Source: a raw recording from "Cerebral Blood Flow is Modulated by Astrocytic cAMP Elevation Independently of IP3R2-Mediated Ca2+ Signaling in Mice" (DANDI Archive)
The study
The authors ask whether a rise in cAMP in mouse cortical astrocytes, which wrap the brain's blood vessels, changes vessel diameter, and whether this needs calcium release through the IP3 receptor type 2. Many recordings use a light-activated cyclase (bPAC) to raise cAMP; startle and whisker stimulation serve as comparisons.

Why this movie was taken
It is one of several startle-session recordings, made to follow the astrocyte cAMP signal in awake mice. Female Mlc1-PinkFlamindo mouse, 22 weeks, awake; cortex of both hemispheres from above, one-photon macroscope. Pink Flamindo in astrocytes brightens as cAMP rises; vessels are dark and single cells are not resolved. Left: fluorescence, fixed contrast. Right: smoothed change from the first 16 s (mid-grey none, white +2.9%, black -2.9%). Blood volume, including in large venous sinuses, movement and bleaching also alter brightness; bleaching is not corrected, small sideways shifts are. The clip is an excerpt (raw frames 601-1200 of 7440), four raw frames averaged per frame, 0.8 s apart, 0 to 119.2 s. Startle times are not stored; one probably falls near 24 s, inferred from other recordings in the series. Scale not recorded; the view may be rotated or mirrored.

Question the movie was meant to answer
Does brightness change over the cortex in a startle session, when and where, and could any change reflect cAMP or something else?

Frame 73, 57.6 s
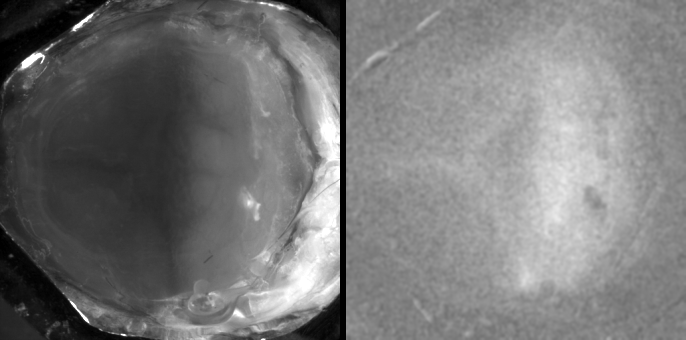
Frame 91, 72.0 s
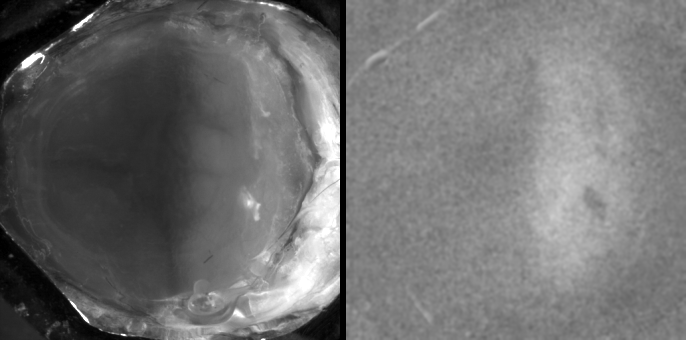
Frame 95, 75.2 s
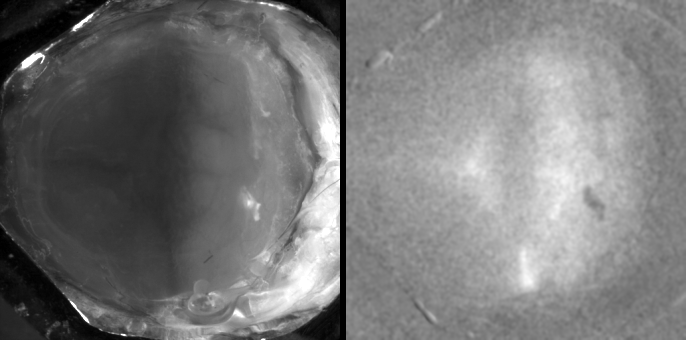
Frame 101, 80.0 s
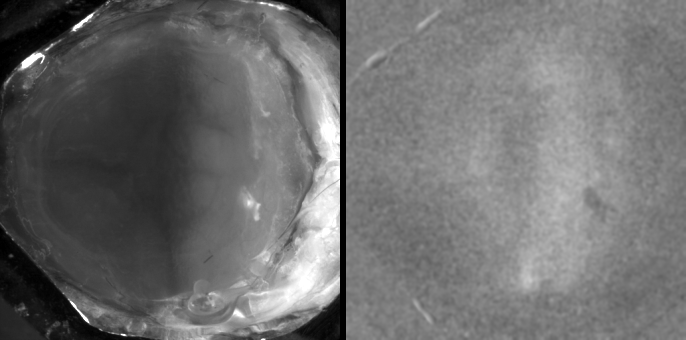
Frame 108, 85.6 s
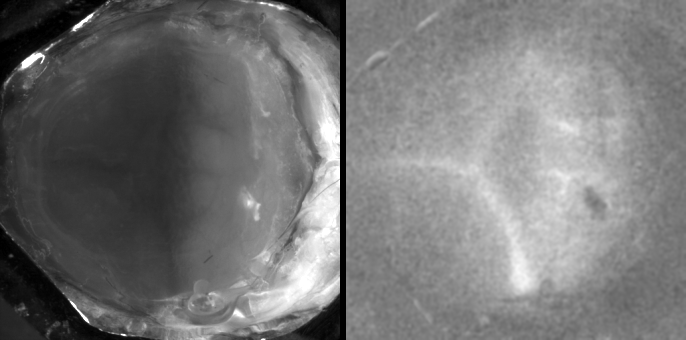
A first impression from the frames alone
A lens of tissue between the sinus arms stays dim while tissue just beyond it brightens. Seen: a darker strip or oval between the confluence and the band persists at 44-60, 74-80, 81.6-91.2 and 98-105 s, so the band is bounded by the straight fluorescence step and not by the sinuses. By 64-72 s the Y is gone and the band still ends at this line. Scattered light from the sinuses should fade with distance, so it does not predict a dim gap next to them. Inference: three tissues may meet here: cortex, then midbrain inside the fork, then cerebellum beyond the step. If so, the responding cells could be Bergmann glia, cerebellar astrocyte-like cells known to respond strongly to noradrenaline during arousal. Thicker overlying tissue, poorer clarity, or blood in an unseen vein over the lens could also suppress signal there.

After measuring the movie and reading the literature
Brighter band behind mouse cortex after startle
In five of five mice in startle sessions, tissue behind the cortex stayed brighter for tens of seconds than the strip just in front of it, but the strip's 'dim gap' is about half due to image scaling and is not always there, and whether cAMP, blood or sensor content causes the rest is untested.

Neither a cAMP-insensitive sensor, a beta blocker, a blood channel nor histology is available, so what causes the difference described here is untested.

The reader saw a lens of tissue inside the sinus fork staying dim while tissue beyond brightened. The weaker strip is real in the main movie: below the band in every frame from 56 to 132, by 0.90 points against a baseline scatter of 0.087. But it does not stay dim. It is above its own baseline in all those frames and above both cortex boxes in most windows. Nor is it always a gap. At 64-72 s in this movie the profile is a step; across five mice and four windows a true trough occurs in 12 of 20 after correction.

Scaling deepens the contrast. The display divides by raw brightness including a camera pedestal near 1564, against a lens baseline of 2582. Subtracting it raises the lens/band ratio from about 0.5 to 0.68-0.84 in five windows and from 0.27 to 0.41 at 64-72 s. Division did not create the step, which is present in raw change.

What survives is a band brighter than the strip in front at 64-72 s in five of five mice, over a range of pedestals and baselines; moving the lens box 8 px forward abolishes it in one. Over all windows it holds in 18 of 20. The close match to a straight fluorescence step holds in one of five. The anaesthetised movie cannot test it.

Confluence-like signal declines into the lens in all five mice, consistent with light spread, so scatter can make a trough, contrary to the reader's argument. I had also attributed the lens's band-like share to light from the band, but that share persists in distant cortex, so a common tissue or blood response fits as well. The regression is constrained at its seeds.

Blood is not excluded. A selection-free vessel template shows vessel brightening fading by 64-72 s in three of five mice only, and in two mice the band is highest early, with the vessels. Unequal sensor content could also give the step. Movement is unlikely here but not excluded in rec_16130215.

Position, and fold-like divisions in one mouse, suggest cerebellum; Bergmann glia cannot be seen. The source paper was unread; the record is silent. The nearest opened paper shows noradrenaline-dependent calcium in Bergmann glia, including vermis activation after air puff; another shows cortical cAMP seldom following startle. What is new is only the regional difference, in five mice.

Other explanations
The first three may coexist with the account above and with each other.
1. Larger cAMP rise in posterior (possibly cerebellar) astrocytes: about 30%. For: tens-of-seconds plateau, 5/5 mice, survives pedestal correction at 64-72 s. Against: no test separates it from blood or sensor content; in 2/5 mice (rec_16130212, rec_16130210) the band is already highest at 34-39 s, with the vessels, so it is not slow everywhere. Cells unresolved.
2. Equal fractional response, unequal sensor or background light: about 30%. Needs a non-sensor share in the lens of 0.70 (main) or 0.36-0.53 (others) against 0.20-0.30 in the band. Untested.
3. Blood volume in the posterior tissue: about 40%. Against large surface vessels: a response-selected vessel template (even frames) retains 0.09-0.14% at 64-72 s in 4/5 and -0.09% in 1/5, from 0.21-0.92% at 34-39 s. But a selection-free template of dark vessels agrees in only 3/5: 0.17 to 0.02, 0.14 to -0.05 and 0.42 to -0.08%; it is flat in rec_16130212 (0.03 to 0.00) and negative throughout in rec_16130210. Capillary blood is not addressed. Vessel signal also returns at 82-92 s in main (0.32%).
4. Window or cement edge: about 5%; band behind the fork in 5/5 mice, and it changes with time.
5. Movement: under 10% in main, where rim disturbance is 0.53 at the jolt but 0.18 at 64-72 s (baseline 0.11) and does not track the band-lens difference positively (r=-0.25). Not excluded in rec_16130215 (rim 1.64 at 64-72 s), and rim change tracks the difference strongly but inversely in rec_16130212 (r=-0.89).

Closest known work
Nearest opened: PMC7710743 (passages read): noradrenaline-dependent calcium in Bergmann glia during locomotion, and vermis activation after air puff. Same: arousal-driven signal in cerebellar glia. Differs: two-photon calcium via alpha-1A receptors in identified cells; here an unresolved cAMP-sensor band not proven to be cerebellum.
PMC6981284 (passages read), Oe et al. 2020: Pink Flamindo in cortical astrocytes; noradrenergic-fibre stimulation of 10 s or more raises cAMP through beta receptors, while air-puff startle rarely did. Same sensor and state; differs in being two-photon and confined to cortex.
PMC2820553 (word search, no match for Mlc1) and PMC10487464 (word search, no match) gave nothing. PMC5544736 (opening only): the sensor.
Left as new: only that, one-photon, a posterior zone brightens more than the strip in front in 5/5 mice in startle sessions.

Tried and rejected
- Gap as noise: rejected in main (difference about ten times baseline sd).
- Gap as wholly pedestal: rejected at 64-72 s, 5/5 mice below 1 for pedestals 1400-1640. But correction removes the deficit in 2 of 20 mouse-windows.
- 'Artefact' as the whole verdict: withdrawn, because the 64-72 s deficit survives.
- Lens signal as light from the band: not supported by the distance profile.
- Vessel test: my first template shared frames with its test window and was selected on response; redone on held-out frames and with a selection-free template, which supports it in 3/5 only.
- Excerpt and processing: the raw change, before division by baseline, also steps in main (6.4 at x=160, 46.6 at x=200), so division did not create it. Baseline choice moves the main ratio from 0.35 to 0.55. Four-frame averaging and smoothing can blur an edge but not make a 30-px zone difference (inference). Raw frames outside the excerpt were not available; bleaching is uncorrected, though zone-specific brightening is opposite in sign to bleaching. One-photon projection sums depth and can mix tissues; not testable here.
- Boxes were placed by eye.

